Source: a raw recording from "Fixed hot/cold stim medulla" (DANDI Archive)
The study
The authors image live larval zebrafish by two-photon microscopy while the water flowing past them is warmed and cooled, to study how neurons of the medulla represent hot and cold.

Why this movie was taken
It is one of many; hindbrain planes were recorded one after another, each during its own run of the same temperature sequence. This is plane index 13 of fish 90 (5 days old, nac -/-; Elavl3-H2B:GCaMP6s), aimed at the medulla; neighbouring regions may be included. GCaMP6s is in neuronal nuclei: each small spot is a nucleus, brighter when its neuron is active. One grey panel, 171 frames, 0-1068 s, each a 6.3 s average of 15 raw frames, so faster events are blurred. Pixels 0.893 µm; smoothed; fixed contrast, gamma 0.75; no motion or bleaching correction. Speckle is photon noise; focus can drift; the view may be rotated or mirrored. Approximate temperature (°C): 24.8 to 28 s; 18.7 by 77 s; 25 at 102-135 s; 30.7 at 160 s; 28.7 at 194 s; 33.8 by 224 s; 32.4 at 251-319 s; 18.9 by 414 s, held to 497 s; 25 at 541-626 s; 32 at 661-737 s; 25.7 at 805 s; 24.5 at 867 s; 18 at 922-970 s; 29 at 1003-1020 s; 25.3 at 1050 s; 30.7 at 1068 s.

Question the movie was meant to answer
Does nuclear fluorescence in this plane change as the water warms and cools, and if so where and when?

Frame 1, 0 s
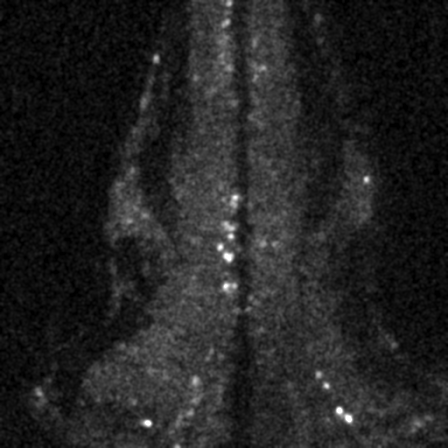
The neurons are resting in near-neutral water at about 24.8 °C, so this frame serves as the baseline before cooling begins. The plane cuts through both halves of the hindbrain, packed with dim neuronal nuclei on either side of a dark, cell-poor midline. The narrower end probably leads toward the spinal cord. Lateral cell groups flank each half, partly set off by dark, cell-poor gaps. In other planes of this fish they merge with the medulla, so they are more likely lateral medullary neurons wrapped around neuropil than separate sensory ganglia, though their identity is uncertain.

In larval zebrafish, other work shows that trigeminal and other somatosensory neurons detect water temperature and pass it to hindbrain circuits, which extract level and rate of change and adjust swimming. Calcium entering a firing neuron reaches its nucleus and brightens H2B:GCaMP6s, slowly enough that the signal outlasts the spikes. The warming and cooling sequence will test which cells follow heat, cold, or the change itself.

Most nuclei are near background now, but a compact string beside the midline is bright on one side, with only weak counterparts opposite. Bright nuclei also lie in oblique rows toward the broad end, and one sits in a lateral group. These may be spontaneously active, perhaps motor-related, or simply express more indicator; a tilted plane could add to the asymmetry. Only their changes with temperature can distinguish these possibilities.

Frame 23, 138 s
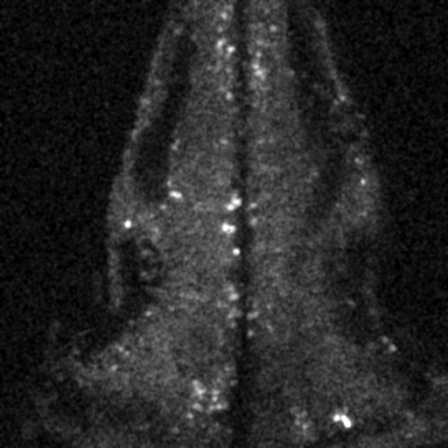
The first cooling and rewarming recruit two different sets of neurons, one after the other. As the water cools from 24.8 to 19 °C, a nucleus near the broad end on the string's side brightens from about 31 s, and many small neighbours join by 75–81 s along with narrow-end nuclei. They have faded by about 100 s as the water returns to 25 °C. This is the first cold candidate, and depth alone is a poor explanation because the tissue outline has a similar shape once they have faded.

Rewarming then activates the lateral group beside the string's half of the brain. Four nuclei there rise together from 106 s, peak at 119 s and are dim again by 131 s. The water holds near 25 °C throughout and the outline is almost unchanged from 119 to 131 s, so this looks like real, transient firing triggered by the end of cold or by warming. Weak partners appear in the lateral group opposite. One of the four was already fairly bright at 25–56 s, before any warming, so it is not purely a warming cell.

The midline string stays bright on the same side before, during and after cooling, which weakens the idea that temperature drives it and favours sustained activity or high indicator expression. Its exact pattern changes as the plane drifts slightly.

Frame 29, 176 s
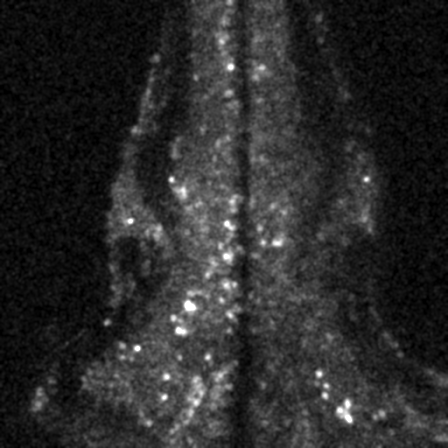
Warming to about 30.7 °C at 160 s coincides with the broadest brightening of hindbrain nuclei so far, making these cells heat candidates. It is strongest on the string's side: an oblique group toward the broad end appears by 157 s, is intense at 163 s and stays bright at 176 s, although the water has begun to cool slightly. Its leading nucleus switches on within one step as the water passes about 30 °C. More midline nuclei follow at 170 s. Opposite, a small medial group is bright at 157 s and a short row near the broad end appears at 170 s. Such persistence could reflect sustained firing or slow nuclear calcium clearance.

Focus remains an alternative for the later arrivals: the lateral tissue outline changes abruptly between 163 and 170 s. The oblique cells rise before that shift, while the outline is stable, and are therefore the better candidates. Warmth-driven swimming could also recruit them. The lateral-group nuclei that lit on rewarming from cold stay dim, so they do not answer every warming; they may need a preceding cold step, or a lower temperature range.

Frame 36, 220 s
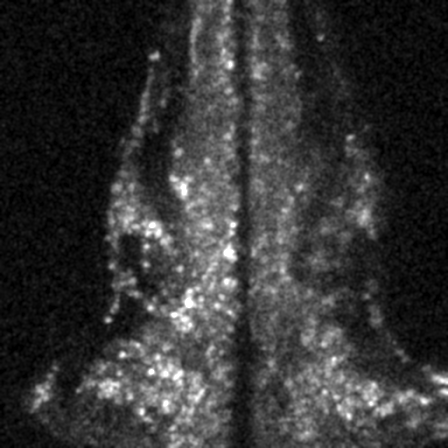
Near the second heat peak, many hindbrain nuclei brighten together, as expected if strong warming recruits a broad population. The surge comes late: the tissue shows little overall rise through 207 s and only a modest one at 214 s. By 220 s, with the water close to 33.8 °C, dense groups near the broad end are bright on both sides, along with the oblique group on the string's side. Heat-driven sensory input and the motor activity or arousal it triggers could both contribute.

The lateral groups also brighten, most strongly on the string's side, so heat reaches them too or they share in the general arousal. However, their isolated bright nuclei fade as neighbours appear and the tissue outline changes, so the plane has moved as well, perhaps because the fish struggled.

Before the surge, activity near the midline passes between the two halves. The oblique and midline cells dim at 182 s while a medial cluster lights opposite, the string's side recovers from 188 s, and the opposite cluster returns at 207 s. The outline stays steady through 207 s, so focus is an unlikely cause. Alternating left-right activity, as in turning circuits, fits better.

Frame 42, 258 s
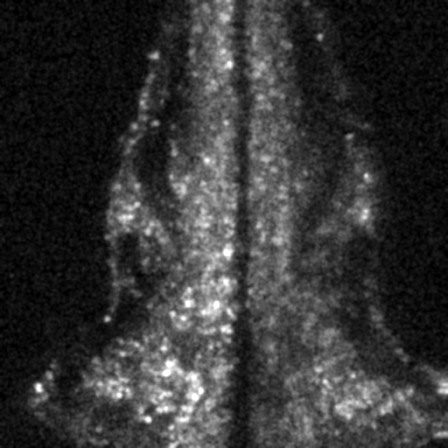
With the water past its 33.8 °C peak and settling near 32.4 °C, the dense groups near the broad end stay bright on both sides, though the side opposite the string weakens somewhat after 239 s. This persistence over more than 30 s fits neurons reporting sustained heat, or a lasting aroused state, better than neurons responding only to warming.

Other groups behave differently. The oblique region stays active with only a modest dip after 220 s. The lateral group on the string's side holds its brightness until about 239 s and then falls by roughly a quarter, which could reflect adaptation or waning arousal as the water eases off its peak. Between the oblique group and the midline, a patch of nuclei is bright at 239 s, dims by 245–251 s and returns more strongly at 258 s, together with the narrow end of the same half, while temperature barely changes. The tissue outline is steady over these steps, so the fluctuation is probably real, intermittent firing on one side, perhaps motor-related.

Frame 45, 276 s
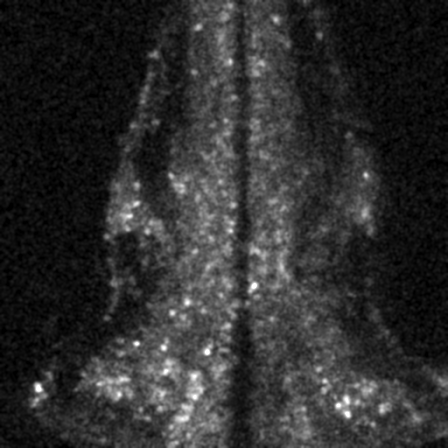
The water holds near 32.4 °C, yet activity falls unevenly, so these cells are not all simply reporting temperature. The nuclear patch between the oblique group and the midline fades stepwise from 258 to 270 s, and by 276 s only a few small bright nuclei remain. Falling drive, through adaptation or the end of a motor bout, followed by nuclear calcium clearance could produce this decline.

The dense broad-end group on the string's side keeps its brightest cells through 270 s, then weakens by 276 s, while a few nuclei in the opposite group stay bright. Sustained heat coding therefore remains possible, but for fewer cells than I suggested at 258 s.

The last step looks like a handover between sides. As midline cells on the string's side fade at 276 s, medial nuclei opposite grow brighter; one of them is already faint at 270 s. The tissue outline hardly changes across this step, so alternating activity explains the exchange better than a focus shift. The lateral group on the string's side has been declining since 258 s and drops further at 276 s, giving no sign of a new sensory response.

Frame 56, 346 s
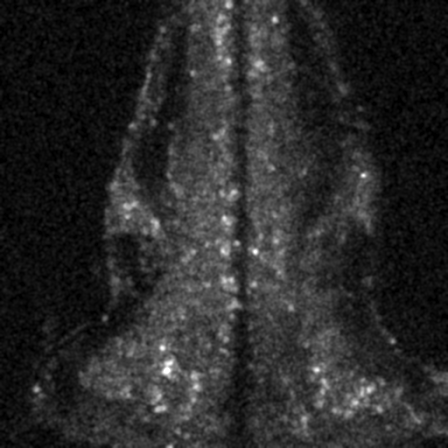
Hindbrain activity now passes back and forth between the two halves while the water stays hot. Medial nuclei opposite the string lead at 276–282 s. At 289 s the string's side bursts, brightening oblique nuclei, midline cells, the medial broad-end column and the narrow end of that half. The opposite medial cluster leads again at 295 s, and smaller exchanges follow, toward the string's side at 326 s and away from it at 314 and 333–339 s. Because the water holds near 32.4 °C until 319 s, temperature alone cannot time these switches, and the tissue outline is as steady across them as between them, so a rocking plane is an unlikely cause.

In other larval zebrafish, left and right hindbrain populations alternate and predict turning direction, and warmer water makes them switch faster (PMC10171858). These neurons may belong to such a turning network, though no behaviour is recorded and 6 s averages miss faster switches.

Cooling begins after 319 s. By 346 s, at roughly 28–29 °C, activity on the string's side is sparser, perhaps as heat drive falls. A small cluster there and many nuclei in the opposite broad-end group stay bright, so they have not switched off with early cooling. No clear cold-activated group or lateral-group response appears yet.

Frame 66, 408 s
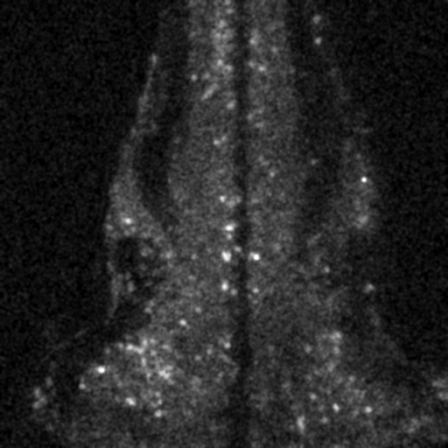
Cooling from roughly 29 to 20 °C changes which hindbrain neurons are bright. The dense broad-end group opposite the string fades by about 377 s, leaving scattered nuclei. The compact cluster on the string's side lasts longer, fading mainly after 377 s. These declines fit waning heat drive followed by nuclear calcium clearance, with some cells holding their activity longer.

As that cluster fades, many small nuclei beside and lateral to it brighten from about 390 s and are stronger by 408 s, when the water is cold. They lie where small nuclei also lit near the end of the first cooling at 75–81 s, which makes a response to cooling more likely. The opposite half joins more weakly. Gradual focus drift could still swap one cell layer for another, because the lateral outlines change slowly and new nuclei appear near the narrow end.

The lateral group on the string's side dwindles to one prominent nucleus, with no sign of a cold response. Several midline string nuclei persist throughout, further weakening a temperature explanation for them. The left-right exchange seen in hot water has all but stopped. The cold hold will test whether the new activity lasts.

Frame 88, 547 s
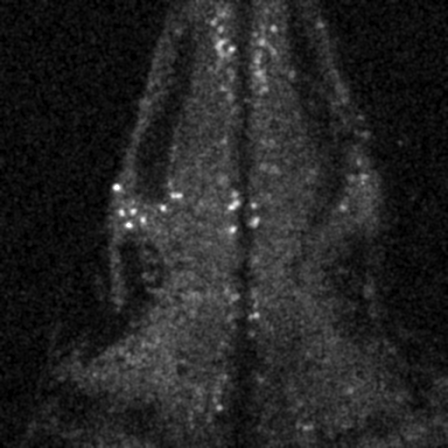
Sustained cold near 19 °C does not hold the broad-end neurons active. The small nuclei on the string's side, my cold candidates at 408 s, fade by 433–452 s and are mostly gone by 477 s, well before rewarming. Scattered nuclei opposite also fade. They probably respond to cooling and then adapt, since they do not report a steady cold level; gradual drift through the cell layers remains possible, since the midline pattern and lateral outlines change too.

Rewarming brings back the response of the lateral group on the string's side. One nucleus stays bright through the cold, neighbours join from about 515–521 s, and about six are bright by 540–547 s near 25 °C, with more in a row toward the hindbrain. Several occupy the same positions as those that lit at 119 s, after the first cold period, so the same neurons probably answer each return from cold. The plane drifts slowly over this interval and the persistent nucleus in the lateral group opposite dims, but each step changes the outline little, so focus is unlikely to produce the whole rise. The neutral hold will test whether this activity lasts.

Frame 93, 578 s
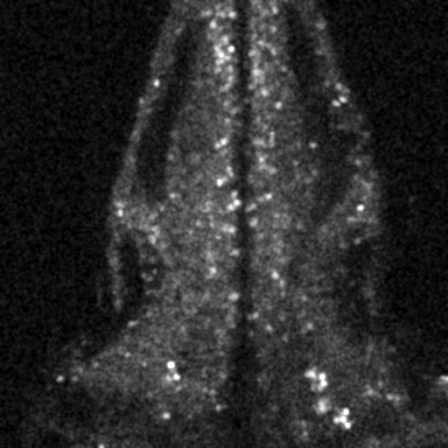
With the water steady near 25 °C, hindbrain neurons become active on both sides, so current temperature cannot be what sets the timing. Near the broad end, a compact pair on the string's side appears at 559 s and is bright by 565 s. Clusters opposite emerge at 565 s and strengthen through 578 s. Midline nuclei toward the narrow end also recruit gradually, then more widely at 578 s. The tissue outline is unusually steady through all of this, so the activation is probably real. The neurons could be responding late to the end of cold, some 30 s after the water reached 25 °C, or firing spontaneously with arousal or swimming.

The lateral group on the string's side does the opposite. Its nuclei are still bright at 553 s, fade from 559 s and are largely dim by 565–572 s, with only a couple bright at 578 s. Because the outline is steady here too, this is a transient response to rewarming that ends by itself, not a signal of a steady 25 °C. The order, lateral cells first and the wider hindbrain afterward, would suit sensory input driving later motor or arousal activity, but the frames cannot show that one causes the other.

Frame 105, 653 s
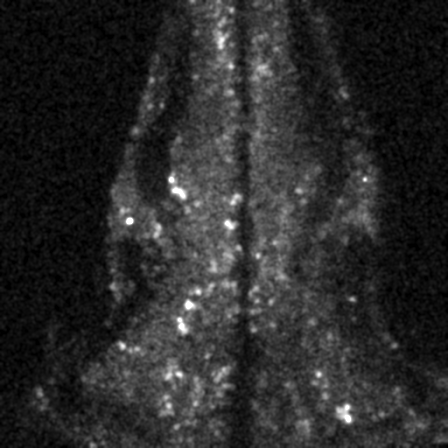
The two-sided activity in neutral water peaks at about 584–590 s and then wanes, and renewed warming recruits hindbrain neurons on the string's side, as in the earlier heat pulses. During the 25 °C hold, narrow-end nuclei dim on both sides, the compact pair holds until about 621 s before fading, and part of the cluster opposite fades, so this activity was transient. A tight cluster opposite persists throughout and does not follow temperature. By 641 s, at roughly 28 °C, the broad-end group on the string's side brightens and nuclei in the oblique region appear faintly. By 653 s, near 30 °C, the oblique nuclei are intense while the opposite half shows little matching rise. The brightest one sits where an oblique nucleus switched on at 157 s at the same temperature, so this neuron is probably driven by heat, although the 289 s burst shows that the region can also fire without a temperature change.

In the lateral group on the string's side, some of the nuclei that answered rewarming from cold brighten briefly at 634–641 s, more weakly than before. Another nucleus there and a row beside the brain's edge start at about 603 s, before warming, so they are weaker candidates. The lateral outline shifts during the warming, so focus drift contributes to some changes.

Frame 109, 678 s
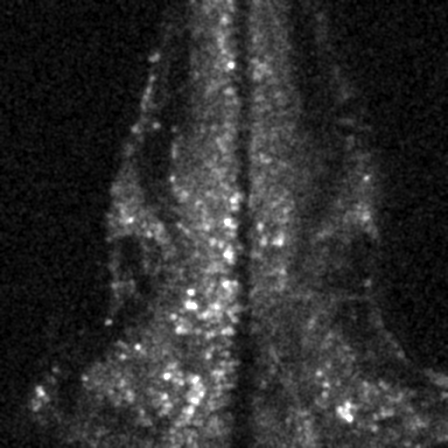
With the water newly settled near 32 °C, a broad population on the string's side fires in a mostly one-sided surge. The oblique nuclei dim at 660 s just as warming ends, when a medial group opposite is bright, recover through 672 s, and by 678 s are joined by many neighbours reaching the midline and by the medial broad-end column. Midline cells strengthen from 672 s. Opposite, only a small medial group and some lateral broad-end nuclei join. This resembles the 289 s burst, also on a steady warm hold and with the same cells on the same side, so heat may favour alternating or intermittent motor- or arousal-related firing rather than drive these cells continuously.

The brain-edge row and the lateral-group nucleus I listed as weak risers fade despite the warmth, which argues against steady heat coding.

The tissue outline changes no more than usual across these steps, and several oblique and midline nuclei brighten in place, so most of the surge is probably real activation rather than a change of focus.

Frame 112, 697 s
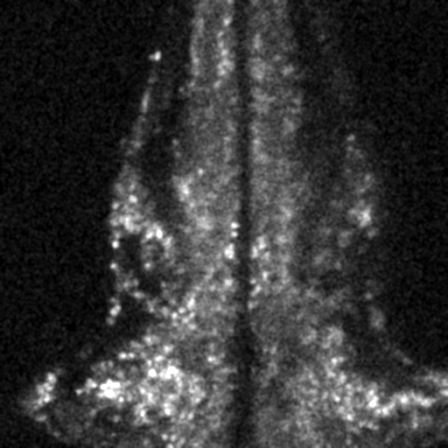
The one-sided surge ends quickly, and a different, two-sided activation follows while the water holds near 32 °C. Most oblique, midline and medial broad-end nuclei dim by 685 s as medial nuclei opposite brighten, another handover between sides. A few oblique nuclei remain in place through 691 s and the outline is steady, so movement does not explain the fading.

At 697 s, dense populations near the broad end brighten abruptly on both sides, most strongly laterally on the string's side, along with the lateral group there. The pattern resembles the late surge at 220 s, also in hot water, which suggests prolonged heat can trigger episodes of widespread firing, perhaps with a struggle and its sensory feedback.

Focus is a real contributor here: the outline makes one of its largest single-step changes of the movie, the tight cluster opposite is no longer distinct among its bright neighbours, the remaining oblique nuclei are replaced by others, and the narrow end shows new edge cells. A struggle could both activate the neurons and move the plane, so the brightening of the lateral group is not clean evidence of heat sensing.

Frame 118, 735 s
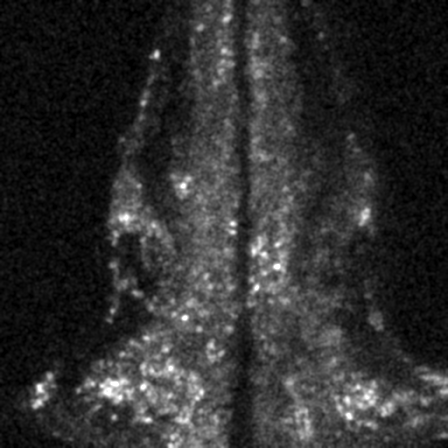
The broad-end populations stay active on both sides for the rest of the 32 °C hold, so their brightening at 697 s was more than a momentary surge. They become patchier, and the opposite group narrows to a compact cluster by 735 s. Sustained heat drive or slow nuclear calcium clearance could support this. The lateral group on the string's side fades to mainly one bright spot despite constant heat, as expected if it adapted or had answered a struggle.

Nearer the midline, the two sides take turns: nuclei on the string's side dominate at 716 s, the medial cluster opposite at 722 s, the first side again, less strongly, at 729 s and the opposite cluster at 735 s. The same two regions exchanged activity during the first hot hold, and the tissue outline stays steady through these switches, so this is probably real neural alternation rather than a rocking plane. In other larval zebrafish, left and right hindbrain turning populations alternate and warm water speeds their switching (PMC10171858). This may be such a circuit, but 6 s averages are too coarse to measure its rhythm.

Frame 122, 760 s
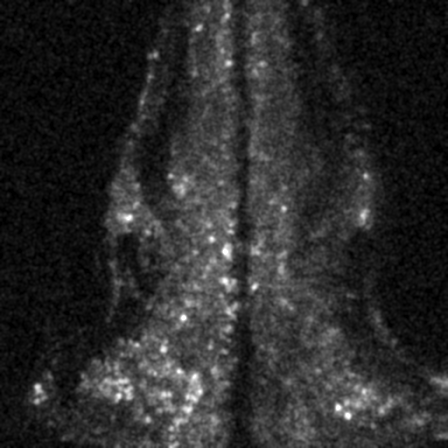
Hindbrain neurons beside the midline keep switching between sides as cooling from 32 °C begins, reaching roughly 30 °C by 760 s. The medial cluster opposite the string weakens at 741 s while cells on the string's side emerge and become bright by 748 s. A smaller set of the opposite cells returns at 754 s as midline cells on the string's side almost vanish within one step, then the string's side dominates again at 760 s. Repeated exchange strengthens the idea of mutually inhibiting, turning-related circuits, though sampling is too coarse to measure a rhythm. One nucleus lateral to the midline stays bright in place throughout, against wholesale focus change.

The broad-end populations dim on both sides, the opposite one to mainly two bright nuclei. This fits waning heat drive, but the thinning lateral outline at 760 s leaves focus as a rival for that last step. The lateral groups fade gradually and show no clear cooling response.

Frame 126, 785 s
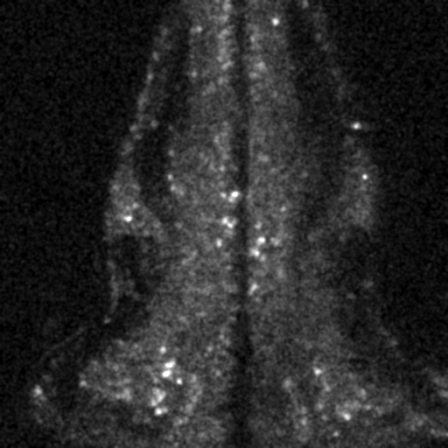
As the water cools from about 30 to 27.6 °C, the broad-end population on the string's side thins: its lateral patch and medial column fade stepwise from 766 to 785 s. This fits falling heat drive and nuclear calcium clearance. A compact pair within it does the opposite, dim at 760–766 s, bright at 773 s and still bright at 785 s beside neighbouring nuclei that stay in place. Its position was also bright during much of the hot hold, so this is probably a lasting, fluctuating activity that outlives its neighbours rather than a response to cooling.

Midline nuclei opposite are bright from 766 s, and the patterns on both sides still change between frames, but the exchange between sides is now much weaker than in hot water. Its swings shrink as the water passes below about 29 °C. This link to warmth strengthens the idea that heat engages an alternating circuit, although both the drive and the plane are changing at once. The lateral groups show no consistent cooling response; the one opposite mainly loses a nucleus.

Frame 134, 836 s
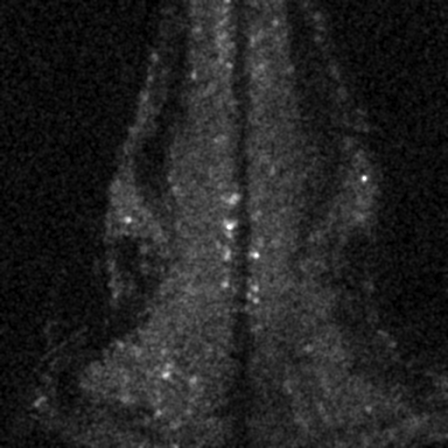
As the water cools from 27.6 to about 25 °C, broad-end hindbrain activity dies down on both sides, consistent with lost heat drive and nuclear calcium clearance. Opposite the string, the cluster fades first, by 804 s; one nucleus stays bright until 810 s, dims at 817 s and is gone by 829 s. On the string's side, the compact pair and its neighbours hold until about 816 s, then fade to one modest nucleus by 836 s. The pair was therefore bright for about 45 s since 773 s, on top of its activity during the hot hold, and it too goes quiet as the water nears neutral. It looks like a late remnant of heat-period activity rather than a signal of neutral temperature.

Midline nuclei remain bright on both sides together from 804 s, so the earlier left-right exchange has stopped, at least for now. One on the string's side appears at 804 s and persists, apparently independent of the broad-end decline. The lateral group opposite keeps one steady nucleus, which argues against large drift there, although faint lateral outlines and midline flicker at 829 s still suggest some movement.

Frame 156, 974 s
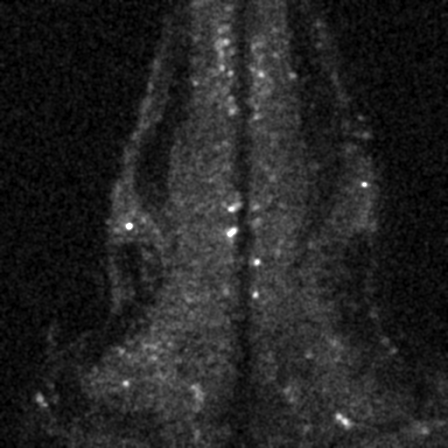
Cooling again recruits broad-end neurons. They are quiet at 861 s near 24.5 °C. On the string's side, two isolated nuclei rise from 885 s as the water passes about 22.5 °C, peak near 911 s at about 20 °C, and many small neighbours join by 930 s. Most have faded by 949 s while the water is still at 18 °C, leaving few bright at 974 s. The two nuclei occupy the positions of two that brightened, less strongly, during the first cooling at 50–75 s. The response now recurs over three coolings, so these neurons probably signal falling temperature and adapt during the hold.

A pair opposite the string reappears by 867–873 s, before much cooling, and stays bright through the hold. The same spot was bright from the start of the movie through the first warming, in neutral, cold and warm water, so it does not report cold.

Narrow-end nuclei brighten on both sides from 861 to 916 s and then fade, perhaps spinal-ward or motor recruitment. The nuclei slide slightly along the body axis, so some depth change is possible, but several midline cells and one nucleus in each lateral group remain in focus. A second lateral-group nucleus on the string's side, bright from about 867 to 910 s, disappears by 935 s; it was also bright in neutral water at 25 s, so it is not a clear cold cell.

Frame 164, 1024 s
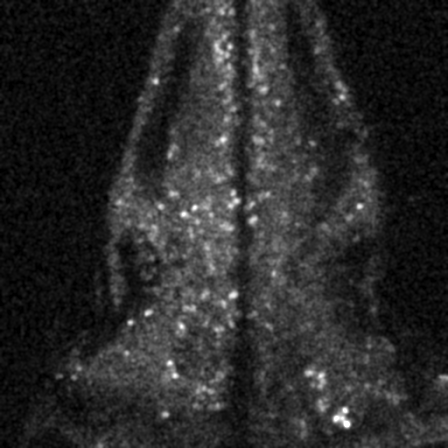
Fast rewarming from 18 °C to about 29 °C recruits cells in the lateral group first and the hindbrain more widely afterward. In the lateral group on the string's side, two nuclei emerge by 993 s, and about five are bright at 1005 s. They lie at the positions that lit at 119 and 540–553 s, again on the return from cold, and the midline nuclei mostly hold their places through 1005 s. This third recurrence strengthens the case for a transient response to rewarming. They largely fade by 1011–1018 s although the water is still warm. The plane moves at that moment, so this fade is less certain than the two earlier ones, which happened in steady focus. The group opposite gains only a few weak nuclei.

The medial broad-end column on the string's side joins at 999 s and strengthens by 1018 s. By 1024 s activity spans much of that half, including oblique cells at positions active in earlier warmings, with narrow-end nuclei on both sides. Heat-driven firing, swimming or a struggle could contribute, but replaced midline nuclei from 1018 s show that part of the change is movement.

The pair opposite that stayed bright through the cold remains bright at 1005 s, near 29 °C, and a cluster occupies that area at 1018 s, as expected if it ignores temperature.

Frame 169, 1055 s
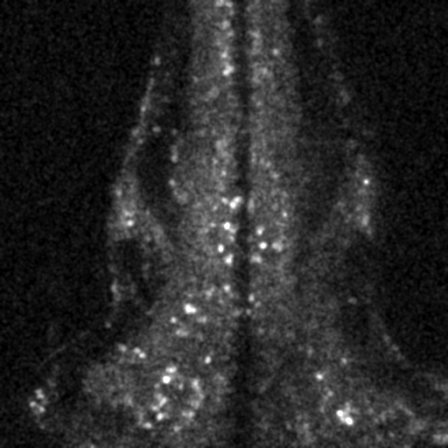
A tissue-wide surge peaks at 1030 s, about 27 s after the water reached 29 °C and just as mild cooling begins. Oblique, midline, broad-end and narrow-end nuclei brighten, and both lateral groups flare together before fading at 1037–1043 s. The tissue outline hardly changes from 1024 to 1043 s, so this is the clearest case so far of real widespread firing, unlike the surges at 220 and 697 s, when the plane also moved. A delayed effect of the fast warming, or a bout of struggling, would explain it better than the slight cooling.

On the string's side, a compact pair of cell groups just above the broad end strengthens through 1043–1049 s and dims by 1055 s. At least one nucleus sits where the oblique heat candidate lit at 157 and 653 s, so these are probably the same heat-recruited neurons, answering late and outlasting the warmth. A compact group nearer the broad end also joins.

Opposite, a lone paramidline nucleus fires from 1030 to 1043 s, and a broad-end group peaks near 1037 s, then weakens. The neighbouring cluster stays bright throughout, as it has at many temperatures.

By 1049–1055 s the lateral outlines thin and many nuclei are replaced, so the plane has moved. The midline pairs, broad-end ring and far-lateral cluster now visible therefore cannot be read as a rewarming response.

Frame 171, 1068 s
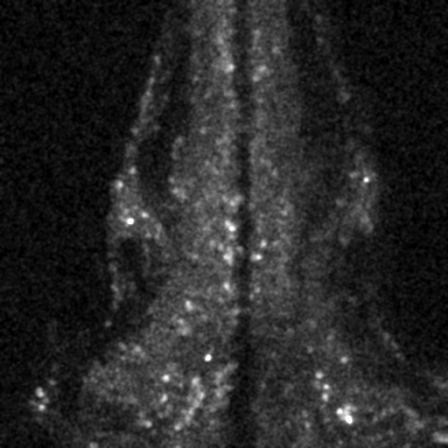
Rewarming from about 25 to 30.7 °C coincides with renewed activity in the lateral group on the string's side. It is dim at 1062 s, but by 1068 s one nucleus is intense and a few neighbours have appeared. The group opposite mainly keeps its one bright nucleus. This differs from the responses at 119, 540–553 and 1005 s: fewer of the same nuclei are bright, the warming starts from neutral rather than cold water, and the plane lies at another depth. It is therefore a weaker example, and the movie ends before any fading could show.

The hindbrain shows no broad heat surge yet. On the string's side, the broad-end ring thins and the oblique and midline nuclei dim, perhaps as the earlier firing decays, while a faint medial column appears at 1068 s, as in earlier warmings. Opposite, a short row beside the persistent cluster strengthens at 1062 s and holds, a weak warming candidate.

A lone nucleus that nearly vanishes at 1062 s and returns bright suggests focus still wavers, so the column's late appearance is uncertain. Overall, transient responses to cooling and to rewarming recur more convincingly than any sustained code for hot or cold.

